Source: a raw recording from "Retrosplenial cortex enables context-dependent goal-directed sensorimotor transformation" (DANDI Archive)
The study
Thirsty head-fixed mice get water for licking within 1 s of a 3 ms whisker deflection, but only in one of two background noises; licking after a tone is always rewarded. It asks how context changes cortical activity from sensation to movement.

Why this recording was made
One of many sessions pairing widefield imaging with a blue laser aimed at one site per trial, to excite inhibitory neurons (VGAT-ChR2, inferred) and silence cortex locally. Left dorsal cortex through the skull; jRGECO1a, brighter means more population calcium; no single cells. One dF/F panel, -3.4% (black) to +13.8% (white), each pixel's 25th percentile subtracted. Anterior right, lateral up, midline along the bottom; top right corner outside the brain, may flicker. Four 5 s trials joined (jumps at 5, 10, 15 s); 0.1 s per frame (5 raw frames averaged); 27.8 µm pixels enlarged 2x. Brown noise, whisker unrewarded. 1 s: whisker, laser at x 61%, y 17%, lick ~1.3 s, no water. 6 and 16 s: no stimulus. 11 s: whisker. No lick response in the last three; their laser is at a control site off the left edge. Laser lasts 1 s. Blood volume, motion and bleaching uncorrected; a bright laser spot would be artefact; other movements unlisted.
Question: does the signal change around whisker, laser or lick, where and when, and do trials differ?

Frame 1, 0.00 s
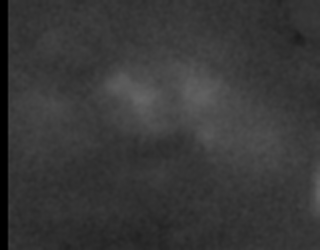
The dorsal cortex of this mouse is at low, uneven ongoing activity one second before the first whisker stimulus. Two diffuse patches of population calcium, only a few percent above each pixel's low baseline, sit in mid-lateral cortex. One is elongated and lies close to whisker somatosensory cortex. The other is further forward, close to tongue/jaw somatosensory cortex, with a faint extension toward anterior-medial cortex, while the neighbouring medial cortex is dimmer. No stimulus has been delivered, so they probably reflect spontaneous activity or unrecorded movement, with some blood-volume contribution possible. The glow at the extreme anterior edge is more likely a border effect than activity.

jRGECO1a reports calcium entering active neurons, pooled over many cell bodies and neuropil. In other work, a whisker deflection travels through brainstem and thalamus to primary and secondary whisker cortex, then to whisker motor cortex within tens of milliseconds; licking engages frontal and tongue-jaw motor areas. Blue light on VGAT-ChR2 interneurons should release GABA and suppress nearby pyramidal cells.

The first trial combines whisker and light on lateral cortex, lateral to the anterior patch, and the mouse licks although this context gives no water. The later trials move the light just beyond the posterior edge of the imaged field, with or without the whisker; whether it still reaches cortex is not known in advance.

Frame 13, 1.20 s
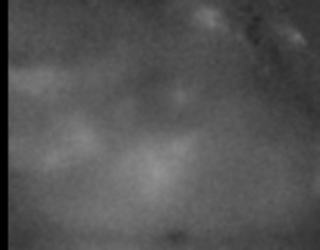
The whisker deflection drives a focal sensory response that broadens across the cortex before the lick. Beforehand, the two mid-lateral patches merge into one strong patch at 0.2 s, which moves forward into tongue/jaw cortex and fades by 0.8 s, in keeping with ongoing activity or unlisted movement. Central cortex then sinks.

At 1.0 s, in the 0.1 s frame that starts with the deflection, population calcium jumps about 2% dF/F in whisker S1, with a weaker companion in S2, while cortex just in front of them darkens further. In other mice a whisker deflection evokes these two foci and then a brief dip in tongue/jaw cortex (PMC8285666). Here the area was already declining and light starts in the same frame, so the dip cannot be assigned to one cause.

Calcium then spreads through posterior and medial cortex at 1.1 s and covers most of the field by 1.2 s, strongest at about 6% in central-medial cortex, about 0.1 s before the lick. This fits whisker input spreading, movement preparation or whisking; the combined stimulus cannot separate them. The cortex between whisker S1 and tongue/jaw S1 rises less than its surroundings, possibly through local inhibition. The small spot just lateral to the laser site is light artefact, because blue light brightens jRGECO1a without calcium (PMC4846379).

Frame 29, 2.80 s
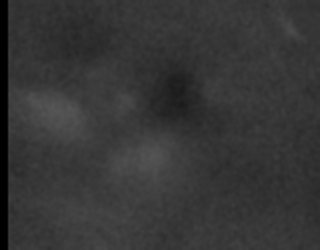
As licking starts at about 1.3 s, the orofacial network fires together. Tongue/jaw S1, tongue/jaw M1 and anterolateral motor cortex rise from 1.2 s and peak at 1.3–1.4 s, forming an arc that is still clear at 1.5 s and largely gone by 1.7 s. This timing and place fit lick preparation and execution, though whisker input could contribute. Central-medial cortex stays near 6% until 1.7 s, perhaps through limb or trunk movement, and weakens by 2.0 s.

The light probably silences a patch of cortex posterior-medial to the target. Central-lateral neurons stay about 0.5–1.8% below the tissue around them from 1.0 to 1.9 s, outlasting a brief whisker-evoked dip and ending with the light. They then overshoot their surroundings by about 1% at 2.2–2.4 s, as rebound would predict. In VGAT-ChR2 mice inhibition spreads beyond the lit spot and rebound follows its release (PMC6892606). With one trial, a coincident spontaneous low remains possible.

By 2.8 s most cortex is near baseline and a dark trough reappears at almost the same place without light. A lull in spontaneous firing there is therefore also possible, with delayed blood-volume change perhaps contributing.

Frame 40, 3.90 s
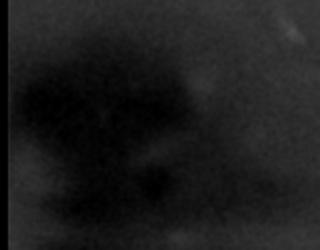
The cortex passes from a focal spontaneous activation into a deep, flickering lull, with no stimulus or light listed since 2 s. By 3.0 s the central trough has reversed into a central-lateral patch of raised population calcium. The patch drops out at 3.1 s, returns as a tighter focus, peaks near 3.4 s and fades by 3.6–3.7 s. Such fast reversals favour changing neural activity over the blood-volume contribution suggested earlier.

The lows then jump between regions. Anterior-medial cortex dips from 3.4 s, and posterior cortex falls sharply at 3.6 s but recovers at 3.7 s, when anterior and central-medial cortex are lowest. The anterior low eases at 3.8 s; by 3.9 s a larger low takes posterior and central cortex near the display floor. Because posterior and anterior lows alternate within 0.1–0.2 s, this is not one wave sweeping across the cortex. Separate populations probably fall silent and recover in turn; neurons in awake, quiet mouse cortex show large 1–10 Hz membrane-potential fluctuations (PMC10263341). That link is a guess without recordings of behaviour or arousal. Blood-volume changes may deepen the low, but its speed makes them an unlikely sole cause.

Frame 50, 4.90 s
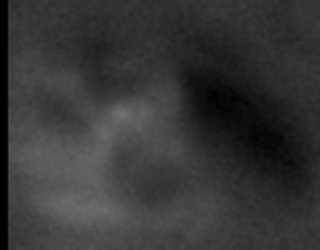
The cortex leaves its lull in quick alternations, still without listed stimulus or light. Central and anterior populations sink at 4.1, 4.3–4.4, 4.6 and, more weakly, 4.8 s, with partial recoveries at 4.2, 4.5 and 4.7 s. The lows are centred in central-lateral cortex; the one at 4.6 s reaches the display floor from there to anterior-medial cortex, and the recovery 0.1 s later includes a small central patch. Posterior-medial cortex is less affected and holds a low bright strip after 4.0 s. By 4.9 s posterior and central-medial cortex are a few percent above baseline, leaving an oblique low across anterior cortex.

Troughs about 0.2–0.3 s apart, each reversing within a frame or two, fit populations falling silent and refiring together at roughly 3–5 Hz. One frame lasts 0.1 s, so the true rhythm could be faster. This resembles the slow fluctuations of quiet wakefulness; unrecorded movement could contribute, but blood volume is unlikely to reverse this quickly. Such spontaneous swings rival many stimulus-period changes, so a single trial gives only weak evidence for a whisker or laser effect.

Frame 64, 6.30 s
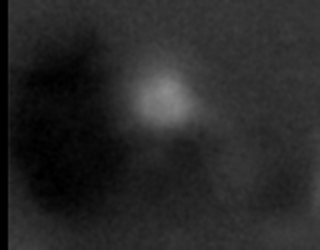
The cortex is in a new, stimulus-free trial, so the change across 5 s is a join, not a transition. Central-lateral cortex starts it active and peaks at 5.2 s in a broad rise that covers much of the field. That activity weakens by 5.4 s, then spreads toward anterior-medial cortex by 5.6 s and splits into a lateral focus and an anterior-medial band at 5.8 s. At 6.0 s it is already a compact central-lateral focus; this fades by 6.2 s and flares again at 6.3 s, while posterior cortex falls close to the display floor.

With no whisker deflection or lick response, the focus is probably spontaneous or driven by unlisted movement. It recurs near the 3.4 s patch, suggesting a locally connected sensory population that readily fires together.

The posterior fall begins in the first 0.1–0.2 s of light, and the control site lies just beyond that edge. In other recordings from this mouse and two others, light at the same site lowers posterior cortex in the same way, so stray light recruiting inhibitory neurons is the likelier cause. A posterior low at 3.9 s came without light, so a spontaneous lull may add to it.

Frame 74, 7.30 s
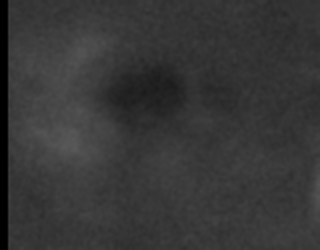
Posterior cortex stays depressed for almost the whole control-site light, which supports stray-light inhibition. Its core is near the display floor at 6.3, 6.5, 6.7 and 6.9–7.0 s, with partial recoveries between, the fullest at 6.4 s. The low reaches central-medial cortex at 6.5 s, as the central-lateral focus weakens and spreads forward. At 6.6 s it shrinks back toward the posterior edge and posterior-medial cortex is briefly raised. By 7.0 s a compact posterior trough sits beside a small active arc in central-lateral cortex.

The trough begins to lift at 7.1 s, just after the light, and by 7.3 s posterior cortex is slightly raised while central-lateral cortex is low. This release is what silencing would predict; whether the small excess is rebound cannot be told. The brief recoveries, about 0.2 s apart, resemble the fast troughs near 3.9–4.8 s without light, so a spontaneous rhythm probably rides on the inhibition, and unlisted movement could contribute. The opposite states of posterior and central-lateral cortex might reflect lost excitation between them or separate rhythms; the movie does not show which.

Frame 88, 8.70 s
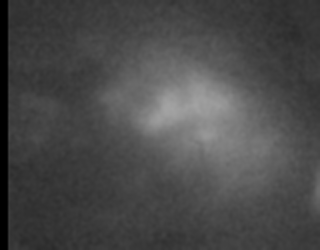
The cortex leaves its lull and builds its strongest activation of this stimulus-free trial so far, mainly in central and anterior cortex. The central-lateral low moves forward and medially by 7.5 s and shifts back at 7.6 s, while posterior cortex stays raised. By 7.8 s posterior cortex has fallen, and population calcium rises in two small foci, one where the low had been. These collapse at 7.9 s, and by 8.0 s activity lies further forward, around tongue/jaw cortex, in a lateral patch with a weaker anterior-medial partner. A central-medial focus joins at 8.2 s and is gone by 8.5 s, when a continuous oblique band and a separate central-lateral focus remain. By 8.7 s these merge into a strong arc.

The paired lateral and medial rise, also seen at 5.8 s, probably reflects linked sensory and motor areas recruiting each other, spontaneously or with unlisted movement. The light ended 1.7 s earlier, so direct rebound is unlikely. The band covers the same tongue/jaw and anterolateral areas as the 1.5 s arc, which therefore cannot be treated as specific to licking.

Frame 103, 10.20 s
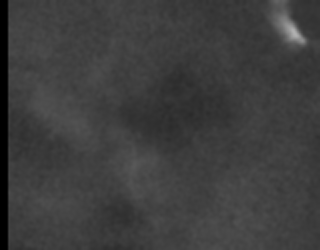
The cortex lets its broad activation go unevenly: by 9.0 s central-lateral neurons have quieted while an anterior band and a small focus medial to it keep firing. The band strengthens by 9.2 s, sharply bordered by the low behind it, so neighbouring populations are in opposite states. By 9.4 s a focus has appeared within that former low and the band reaches anterior-medial cortex; by 9.7 s it breaks into weak patches as a posterior patch rises. Local networks probably fire and fall silent in turn, with unlisted movement possible; no stimulus or light explains this late sequence.

The third trial begins at 10 s, so that change is a join. Central and elongated posterior patches, the latter resembling the one at 0 s, fade within 0.2 s, leaving a central low. This suggests a rapid drop in firing before the 11 s whisker deflection, making the pre-stimulus state unsteady again. The bright crescent lies outside the brain.

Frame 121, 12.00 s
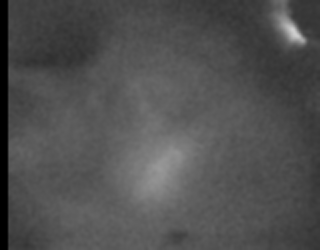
The cortex is flickering between lulls and activity when the whisker moves. The low deepened across central and anterior-lateral cortex by 10.6 s, an oblique anterior band was active at 10.8 s, and nearly all cortex dipped at 10.9 s. In the 0.1 s frame that starts with the deflection, tongue/jaw cortex jumps by about 5% dF/F, and it peaks at 11.1 s. Whisker S1 recovers too, but hardly more than its surroundings, and forms no distinct focus as at 1.0 s. Whisker input may have triggered or strengthened the orofacial focus, but similar activity arose at 8.1 and 8.7 s without a whisker, so chance recovery from the dip is possible.

Posterior cortex sinks further at 11.0 s while most of the rest rises. It had begun to dip at 10.9 s, so light probably deepened a lull already under way. Most of it recovers by 11.7 s, leaving a posterior-lateral remnant that persists at 12.0 s.

The orofacial focus had nearly gone by 11.4 s. By 11.7 s population calcium rose in central-medial cortex with a thin posterior-lateral arm, and by 12.0 s it was an elongated focus within broadly raised cortex. Similar central-medial activity at 1.7 s followed a lick; without one listed here, it could reflect other movement or spontaneous firing.

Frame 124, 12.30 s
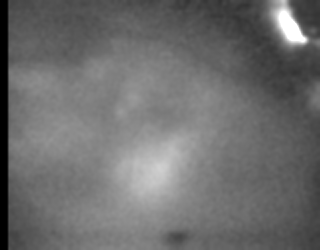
Cortex recruits more of its area about 1.0–1.3 s after the whisker deflection, too late for a direct sensory volley. The central-medial population leads: its narrow focus widens by 12.1 s and keeps strengthening through 12.3 s, extending obliquely forward and lateral. Population calcium also climbs in posterior and central-lateral cortex, where a weak patch at 12.1 s gives way by 12.3 s to small foci further back, while the anterior-lateral margin stays low. The pattern resembles that at 1.3 s, when this mouse licked. No lick response is listed here, but one after the 1 s response window would not be; a late lick, another body movement or arousal is a likely driver, though spontaneous recruitment is possible. The crescent outside the brain brightens too, so motion may add signal, but the uneven pattern argues against a purely optical rise.

The posterior-lateral low lifts within about 0.2 s of the light ending, as release from stray-light inhibition would predict. Because distant cortex rises too, and the central-medial focus began during the light, release cannot explain the whole activation.

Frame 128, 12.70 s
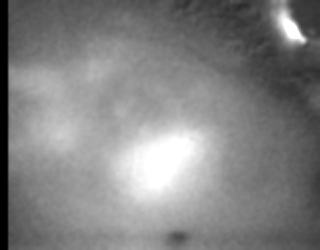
Central-medial cortex now drives a strong regional surge rather than simply sharing in the broad rise. Its population calcium pauses and dips slightly at 12.4 s, then climbs at each step to exceed the +13.8% display ceiling by 12.7 s. The focus grows largely in place, along the same oblique axis extending forward and lateral, as if neurons in one connected territory were firing together more strongly.

This territory probably includes limb or trunk sensorimotor cortex, so a body movement is a good candidate. A fine ripple along the anterior-lateral margin grows at 12.6–12.7 s and hints at tissue motion, but motion alone would not readily produce such a smooth, large focus. In a calcium-insensitive control mouse the same place stayed within about 1% of the field average, whereas here it exceeds that average by about 8%. The broad rise of several percent could still include blood or motion. Posterior cortex also gathers a weaker compact patch by 12.7 s, perhaps a linked sensory area.

The surge peaks so far about 1.7 s after the whisker and 0.7 s after the light, making a direct whisker response or simple rebound unlikely.

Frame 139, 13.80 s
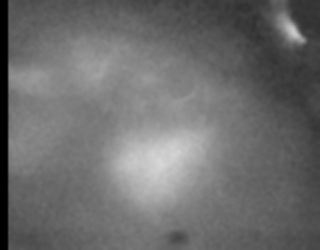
The central-medial population sustains its surge for nearly a second in renewed pulses, then begins to wind down. Its calcium reaches the display ceiling most extensively at 12.8 and again at 13.1 s. The active core contracts between those peaks, draws back by 13.2–13.4 s, and touches the ceiling once more at 13.5 s before weakening from 13.7 s. Pulses about 0.3–0.4 s apart suggest renewed bursts, perhaps with repeated movements, rather than one volley slowly decaying. At 13.8 s the focus still stands about 4% above its surroundings, so firing there probably continues.

The broader cortex quiets too, from about 6% on average at 13.1 s to 4% at 13.8 s, while small posterior-lateral foci persist. The ripple along the anterior-lateral margin is strongest near 12.9 and 13.3 s, between the pulses, and subsides by 13.8 s. A body movement that is ending could explain both, but ripple and focus do not rise and fall together. Thin curved lines emerging in lateral cortex are probably shifted or dilated vessels, and blood arriving after the activity, by absorbing light, could hasten the apparent decline.

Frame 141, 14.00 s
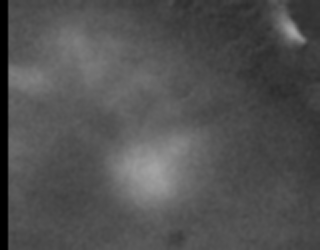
The whole cortex now quiets while the central-medial population keeps its lead. Average calcium falls by about 2% dF/F between 13.8 and 14.0 s, and the focus falls with it but remains about 4% above its surroundings. Its forward-lateral arm holds the strongest calcium at 13.9 s but drops sharply by 14.0 s, leaving a weaker, rounder core at the posterior-medial end. The two ends of this territory therefore do not simply decay together; a last brief burst in the arm is possible, though it rests on one frame.

Most of the focus's loss is shared, so this is less a local shutdown than a change acting on much of the cortex. Fading arousal, with firing dropping widely, would fit. Blood volume or motion could add to it, since the crescent outside the brain dims too and shared changes of a few percent occur in calcium-insensitive mice. Small posterior-lateral foci outlast the fall, pointing to separate local activity there.

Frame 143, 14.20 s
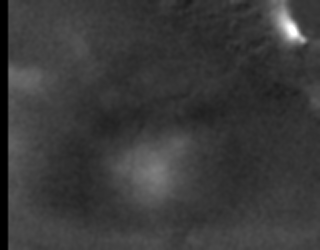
The cortex keeps quieting, now mostly as one: between 14.0 and 14.2 s the central-medial focus loses roughly 2–3% dF/F, and the tissue around it falls by nearly as much, to near baseline. The focus still stands out by about 4%, no less than at 13.8 s, so its neurons have probably kept firing while the cortex around them returned to rest.

The fall is deepest in central-lateral cortex and in a partial dark ring around the focus, while the midline and posterior margins change less. Local inhibition or a spreading down-state could produce such a ring. Blood arriving about a second after the surge is as plausible, because haemoglobin absorbs light, and thin dark vessel-like lines sharpen just lateral to the focus. The elongated posterior-lateral patch has now largely faded, but the focus at the posterior edge persists.

The crescent outside the brain brightens and the ripple along the anterior-lateral margin strengthens as cortex dims. Their shared dimming at 14.0 s was therefore weak evidence for motion causing the fall, and tissue motion and central-medial activity are not tightly coupled.

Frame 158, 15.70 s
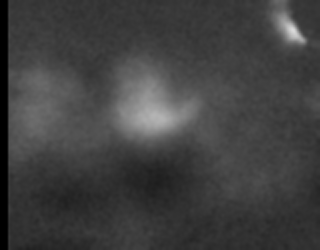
The central-medial population holds out, revives and then gives way before the third trial ends. Its calcium is steady at about 4.4% until 14.3 s and rises to 6.4% at 14.5 s with the cortex around it. It is back near 4% at 14.7 s and close to zero by 14.9 s, when most of the cortex has sunk too. The brief revival needs renewed firing or an optical change, not indicator decay. A dark vessel-like line cuts the focus's posterior edge from about 14.4 s, so blood volume or vessel shift probably shapes the decline, and the last fall may be partly optical. The ripple has mostly gone by 14.7 s while the focus persists.

The change at 15 s is a join. The fourth trial opens with posterior-lateral cortex active and central-lateral cortex low. The posterior patch strengthens as an anterior-lateral focus flares at 15.1 s and is lost by 15.3 s. By 15.4 s anterior cortex is low, while neurons in the former central-lateral low fire. They strengthen by 15.7 s into a curved patch with a forward arm, as posterior activity eases slightly and central-medial cortex falls low.

No stimulus or light is due until 16 s, so this is probably spontaneous or movement-linked. It recalls the 3.4 and 6.3 s patches, and any later change must be judged against it.

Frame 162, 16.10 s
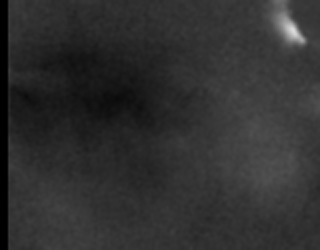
The cortex ends its spontaneous activation before the control-site light is due. The curved central-lateral patch has weakened by 15.8 s as posterior-medial cortex rises slightly, and by 15.9 s both have fallen, leaving a faint remnant. Posterior-lateral activity collapses from about 3.5% to zero in the same 0.1 s, so neither light nor stimulus began this shutdown. A network lull or a movement ending is likelier.

By 16.0 s a low occupies posterior cortex while two weak foci linger ahead of it. By 16.1 s they are gone, and the low deepens in central-lateral cortex, while anterior-medial neurons hold weakly raised calcium. Light may already be deepening the posterior low, as in the other control-site trials, but the darkest tissue is well away from the light's edge and the fall began beforehand. Spontaneous and light-driven suppression therefore overlap here.

The patch loses most of its excess within about 0.2 s. Cellular jRGECO1a signals in visual cortex halve about 0.4 s after a stimulus ends (PMC4846379), so an uncorrected optical change may add to this drop, and slow decay need not dominate the pooled signal.

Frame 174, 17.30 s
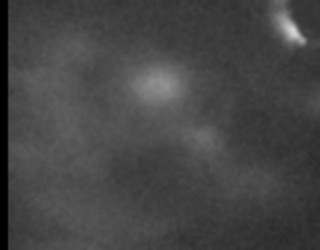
The tongue/jaw sensorimotor cortex fires in repeated pulses without a whisker stimulus or lick response. A population medial to the first trial's laser site rises from 16.2 s, peaks near 16.4 s and is lost at 16.5 s. It returns more strongly at 16.7 s with an anterior-medial arm, collapses by 16.9 s and recovers at 17.0 s. Local excitation terminated by inhibition, or a rhythmic movement, could produce pulses about 0.3 s apart. The focus resembles the one at 11.1 s, weakening my suggestion that whisker input added to it. By 17.3 s the main focus lies further back, with a smaller partner anterior-medially, probably linked sensory and motor populations.

Posterior cortex partly recovers at 16.3 s, falls near the display floor at 16.6–16.7 s, eases at 16.8 s and is low again at 16.9–17.0 s. Its low is almost gone by 17.1 s, just after light offset, and the area is raised by 17.3 s. With the same release after light at 7.1 s, and the same fall in other recordings with light at this site, stray-light inhibition is now the best explanation. A spontaneous lull began this low before the light and probably accounts for its brief lifts.

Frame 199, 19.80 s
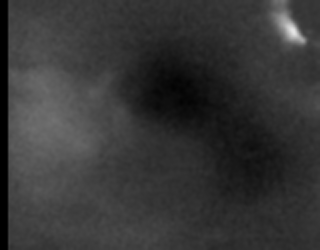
The sensorimotor cortex runs through several more spontaneous activations and then falls silent as a linked network. By 17.7 s the central-lateral focus has given way to an oblique anterior band, which peaks at 17.8 s and fades by 18.1 s as posterior cortex and a small focus just ahead of it rise. The band is strong again by 18.6–18.8 s, with a second focus medial to it. It persists more weakly at 19.0 s, drops out at 19.1 s and flares once more at 19.2 s, centred on tongue/jaw cortex. It weakens by 19.4 s with smaller foci behind it, and from 19.5 s the same territory sinks steadily.

By 19.8 s central-lateral cortex is near the display floor where a focus was active 0.4 s earlier, and the low continues to anterior-medial cortex. The low at 4.6 s had a similar layout, so populations that fire together probably also drop into down-states together. Posterior cortex stays raised, far too long after the light for simple rebound.

No stimulus, light or lick response explains these swings. They are as large as most whisker-period changes, so size alone cannot show a stimulus effect; timing and repetition must.

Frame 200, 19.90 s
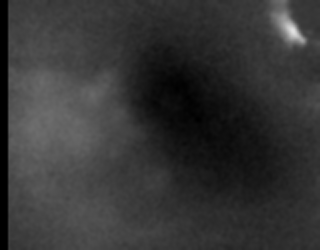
The sensorimotor down-state is still growing as the last trial ends. Within 0.1 s, the cortex between the central-lateral and anterior-medial lows loses calcium, merging them into one broad oblique trough near the display floor whose medial edge advances. Neurons in this intervening tissue probably stop firing as excitation from their silent neighbours is withdrawn, so the low is not confined to the linked territories I proposed at 19.8 s; local spread probably contributes.

Posterior cortex stays a few percent above baseline, and a small focus at the trough's posterior-lateral border strengthens slightly, leaving active and quiet populations side by side. The crescent outside the brain barely changes, so a global optical shift is unlikely, although blood volume or an unlisted movement could still contribute.

With no stimulus, light or lick response near this time, the deepening is probably spontaneous. It reinforces that such swings can obscure any whisker, laser or lick effect in these four trials.

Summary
The dorsal cortex works here as coupled regional populations that fire and fall silent together; jRGECO1a reports their summed calcium. From 0 to 0.8 s mid-lateral patches rose and faded spontaneously. At 1.0 s the whisker drove a focus in whisker S1 and a weaker one in S2; most cortex was active by 1.2 s, and a tongue/jaw-to-anterolateral arc peaked with licking at 1.3–1.4 s. Central-lateral cortex lagged its surroundings until the light ended, then overshot. Regions later flickered without stimulus or light, with lows 0.2–0.3 s apart (3.9–4.8 s). In the second trial a central-lateral focus stood beside a posterior low during control-site light (6.3 s), and a strong arc followed (8.7 s). In the third, a central-medial surge began near 11.7 s, pulsed at the display ceiling from 12.7 to 13.5 s, declined with the rest of cortex, revived at 14.5 s and was nearly gone by 14.9 s. In the fourth, tongue/jaw cortex pulsed about every 0.3 s (16.4–17.0 s), fired again at 17.8, 18.8 and 19.2 s, then an oblique low deepened to the end. Local excitation, inhibition and arousal or movement probably drive these swings.

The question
Partly. Whisker: in trial one whisker S1 rises about 2% within 0.1 s, before the lick; trial three shows no distinct focus there, and its tongue/jaw focus at 11.0–11.1 s resembles those in stimulus-free trial four (16.4, 16.7 s). Lick: the 1.3–1.4 s orofacial arc fits licking, but similar bands occur without one (8.7, 18.8 s). Laser: posterior cortex falls in all three control-site trials and recovers at or shortly after offset, except that most of it recovers mid-light in trial three; the same fall occurs in five control-site trials of other recordings, including this mouse, so the control light is probably not neutral. In trial one a local deficit posterior-medial to the target lasts as long as the light, suggesting silencing. The trials differ visibly, notably in the 12.7–13.5 s surge, but spontaneous swings are as large as most responses. One lick trial and no repeats cannot establish a condition effect.

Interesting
1. Central-lateral and anterior-medial cortex share an oblique band that is active at 8.7 and 18.6 s and low at 4.6 and 19.9 s, running through tongue/jaw and anterolateral motor cortex. This could be a sensory-motor loop that gates both firing and silence. Confidence is moderate for the recurrence, low for the wiring. Seed correlations across sessions and silencing one end would test it.

2. The central-medial surge peaks about 2 s after the whisker with no lick response listed. It could be a limb or trunk movement, a lick after the response window, or delayed arousal. Its local excess of about 8% far exceeds the roughly 1% seen in a calcium-insensitive control mouse, so confidence is high that calcium rose, low on cause; its decline was mostly shared with the rest of cortex and may include blood. Body video, the full lick record and haemodynamic correction would test it.

3. Light at the control site probably recruits inhibitory neurons in posterior cortex. The fall is consistent across eight trials in three mice, but a spontaneous dip preceded light in trials three and four, and brief recoveries occur during it. Confidence is moderate to high for the fall, moderate for the mechanism. Light-off trials, opsin-negative mice with light at the same site and a shielded laser would test it.

